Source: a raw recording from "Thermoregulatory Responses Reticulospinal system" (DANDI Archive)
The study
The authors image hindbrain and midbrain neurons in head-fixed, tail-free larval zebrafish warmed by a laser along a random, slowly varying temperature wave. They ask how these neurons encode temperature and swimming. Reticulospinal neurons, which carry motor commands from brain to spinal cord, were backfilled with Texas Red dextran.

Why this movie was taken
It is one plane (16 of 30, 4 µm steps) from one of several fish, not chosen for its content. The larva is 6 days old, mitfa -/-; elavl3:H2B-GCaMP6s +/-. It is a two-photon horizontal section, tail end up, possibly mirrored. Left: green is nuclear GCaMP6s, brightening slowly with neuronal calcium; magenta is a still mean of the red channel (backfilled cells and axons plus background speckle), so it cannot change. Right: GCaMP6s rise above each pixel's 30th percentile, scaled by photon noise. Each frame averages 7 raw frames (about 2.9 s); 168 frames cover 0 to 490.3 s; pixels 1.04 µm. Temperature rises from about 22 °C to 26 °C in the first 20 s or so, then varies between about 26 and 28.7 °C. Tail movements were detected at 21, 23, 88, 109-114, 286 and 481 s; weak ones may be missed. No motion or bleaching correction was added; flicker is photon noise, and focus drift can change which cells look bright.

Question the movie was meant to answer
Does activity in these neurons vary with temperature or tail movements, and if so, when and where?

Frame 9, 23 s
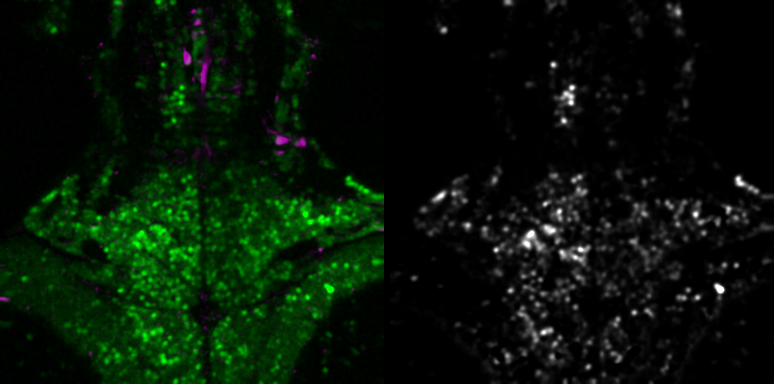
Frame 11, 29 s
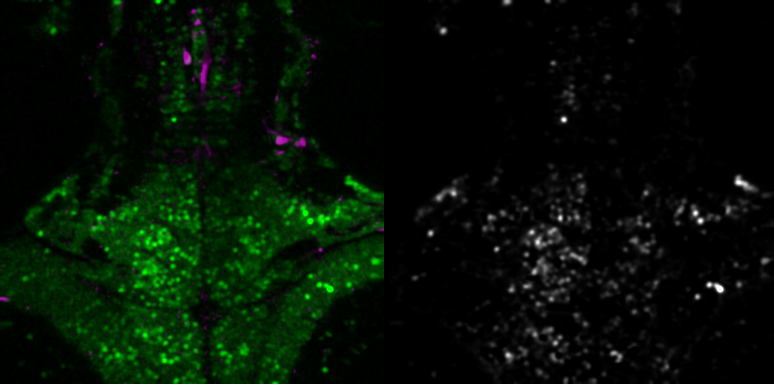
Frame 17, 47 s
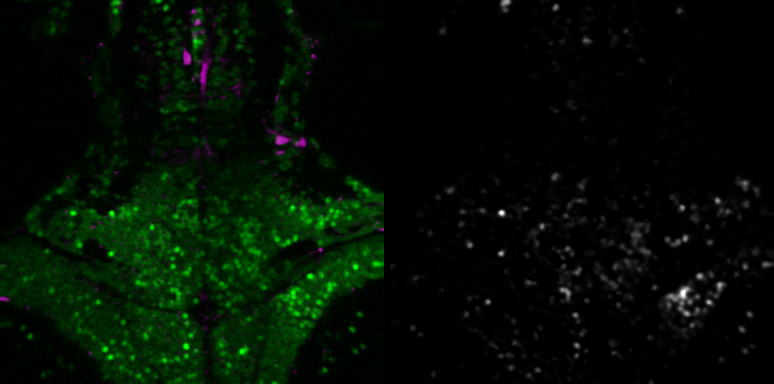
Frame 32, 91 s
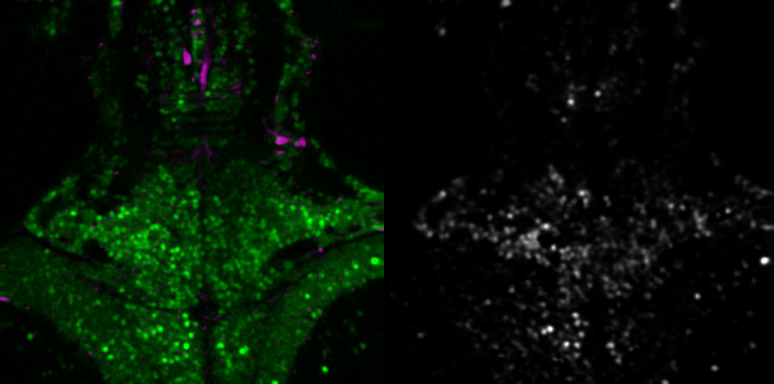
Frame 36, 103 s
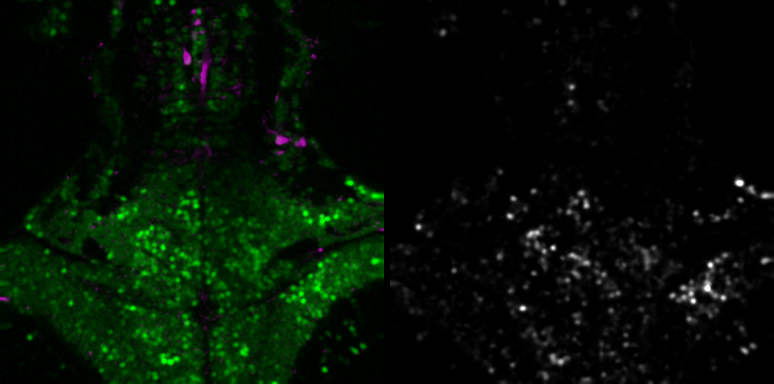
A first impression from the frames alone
The 'compact rostral hindbrain group' is probably two populations that hand over around swims. The notes treat one compact group, but two territories alternate. The group farther from the midbrain leads at 0-15 s, 82-103 s, 279-285 s and weakly at 349 and 446 s, mostly before or at movement or during warming. The group nearer the midbrain leads at 117-123 s, 182-238 s, 420-429 s and 461-476 s, mostly after or between swims. Activity shifts from the first toward the second at 23 to 29 s, 112 to 123 s and 285 to 294 s; both are active at 490 s. The 88 s movement is an exception, because the first group is still leading at 97 s. One reading is a preparatory or warmth-sensitive population passing activity to a persistent post-swim population. This would explain why the pooled group predicted swims so poorly. The territories are seen; the functional split is inferred, and a small axial shift could move the apparent centre.

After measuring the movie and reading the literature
Neighbouring hindbrain neurons swap activity, only loosely with swims
In one young zebrafish, neighbouring nerve cells in a small cluster at the front of the hindbrain are active at different times, but the swap followed only three of five swims, also occurred without a detected swim, did not form two reliably separate territories, and was not cleanly repeated in five other fish.

The claims that fail come first. The compact patch in the left rostral hindbrain does not divide reliably into two territories: one segmentation gave a rostrocaudal separation (p = 0.027), but none of 16 variants did. Nor is a swim-gated handover shown. The balance tipped to the late-active cells at 3 of 5 bouts, which 13% of circular time shifts equal. The mean effect, larger than in all 152 shifts, vanishes without the 109-114 s bout (p = 0.375). Swaps in both directions occur without a detected swim, although weak movements may have been missed.

What is seen is that neighbouring cells do not act together. Of 63 nuclei, 36 fell into a late set and 27 into an early set when clustered without behaviour. Labels agreed in 81% of cells between alternating blocks, against a null 95th percentile of 73%. From about 258 to 282 s, 22 of 36 late cells dimmed while 13 of 27 early cells brightened, nearest opposite neighbours a median 8.4 um apart. By 290-302 s, 19 late cells had risen and 10 early cells had fallen, while the surrounding image stayed stable. Individual nuclei can be watched switching.

Focus drift remains a rival. The early set correlates with the small vertical shift (r = 0.57), and correcting for shift lowers block agreement to 0.70, within the null range. Shift and temperature covary, so the correction may remove real signal too. Fish 07 shows that focus steps can imitate persistent states. Averaging to 2.9 s could hide fast order but not create opposite changes lasting over ten seconds; a single plane cannot measure depth change.

The late mean rose after 5 of 5 bouts (2.6% of shifts), with 25 of 36 cells rising after at least 4 bouts, against 33% of 838 cells elsewhere. The early set ramped unusually before only 2 of 5. After 150 s it followed temperature (r = 0.60), more than any local group elsewhere, but from 30 s on the correlation is 0.17 and unremarkable. That window was chosen afterwards.

None of 5 other movies gave a clean repeat; fish 05 matched on one side only. Planes differ, so this is weak evidence.

The nearest paper opened is the rhombomere-1 heading-direction network (PMC10166860). Its ring dynamics are not found here, and turn direction is unavailable. The source paper was not found and the record does not report this. I conclude that mixed activity patterns are probably real in this plane of one fish; their territories, cause and role in swimming are unproven.

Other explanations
1. Axial focus drift as main cause, about 15%. For: early-set correlation with y-shift 0.57; weaker stability after shift correction; fish 07 shows image correlation falling from about 0.75 to 0.3 with shift jumps. Against: stable surroundings at the 258-300 s swap; neighbours move oppositely and return; at matched shift the early set is brighter before 115 s than after 150 s (2.06/0.33, 1.67/0.51, 1.39/0.86; last bin 5 late frames).
2. Early set is warmth-related, about 35%, not exclusive. For: after 150 s r = 0.60 with temperature, 0.44 after shift correction, above all 27-cell local groups elsewhere (95th percentile 0.46); 14 of 27 early cells exceed 0.3, against 6% of 36 late cells. Against: from about 30 s r is 0.17 (p = 0.36), matched by 27% of local groups; no relation to rate of change (p = 0.12, 0.2). The 150 s cut was chosen after seeing the data.
3. Early set is preparatory, about 10%. For: slopes before 109 and 286 s (0.34, 0.47 per 10 s) lie near or above the 90th percentile (0.37). Against: 3 of 5 bouts (0.18-0.19) are near the 75th percentile (0.17).
4. Heading-direction ring of rhombomere 1, about 15%. For: left rostral and right medial groups correlate at -0.59 after 150 s; phase follows position (0.48; not corrected for spatial autocorrelation). Against: two components explain 47%, not about 80%; radius CV 0.54; phase moves without detected swims; anticorrelated cells are as common in a midbrain control (0.37 vs 0.30).
5. Left-right turning network (ARTR), about 10%. For: persistent and swim-linked. Against: reported in rhombomeres 2-3; this swap is within one side.
6. Slow nuclear indicator: can prolong post-swim activity, cannot make neighbours move oppositely.

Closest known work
Nearest: PMC10166860 (opened), rhombomere-1 heading-direction network of 50-100 GABAergic neurons; activity moves across an anatomical ring after directional swims and is otherwise stable. Same: apparent region, persistence, activity moving between neighbours, left-right anticorrelation. Different: no circular trajectory, lower two-component variance and swaps without detected swims here. The authors found it in 20-30% of fish and cite few swims as one reason for failure. Left as new: only a possible warmth relation of one subset, and a late rise after 5 of 5 bouts, in one fish.
PMC4841782 (opened): ARTR, rhombomeres 2-3, ipsilateral turn activity decaying over 5-10 s. Same: persistent, subdivided. Different: left-right opponency and location.
PMC10171858 (opened): water temperature changes ARTR persistence. Same: temperature and persistent activity. Different: set temperatures, left-right switching.
PMC8260785 (not opened, abstract only): cells ramping before saccades and others tonic in fixation. Same: two classes. Different: eye movements.
PMC13719168 (opened): spinal-projecting neuron anatomy only.

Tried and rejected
- Two separate territories: significant in one segmentation, none of 16 variants, not clear in a check.
- K = 3, 4: lower silhouettes (0.147, 0.144 vs 0.216).
- Fixed lag: cross-correlation with the early set leading peaks at 0.02.
- Ring attractor: criteria not met.
- Controls in the same fish: right tectum gave no separation or swim shift (p = 0.78, 0.53); left midbrain gave stable labels (0.96) without separation (p = 0.43), so stable two-way clustering is not special.
- Right rostral hindbrain: swim shift but unstable labels (0.56), so no mirror pair.
- Fish 07 bistable states: likely focus steps.
- My earlier reading that the temperature relation is as strong across the field was corrected by a check for the period after 150 s.
- Raw-data processing: averaging 7 raw frames (2.9 s) hides order within a bin and could blur a fast sequence, but cannot create opposite changes lasting over 10 s. The left (green) panel was analysed, so the right panel's baseline subtraction cannot be the cause; gamma was reversed, with 0.05% of green pixels saturated. Resizing and smoothing can mix neighbours, which weakens separation. One plane leaves focus change unmeasured. The magenta still was not used.

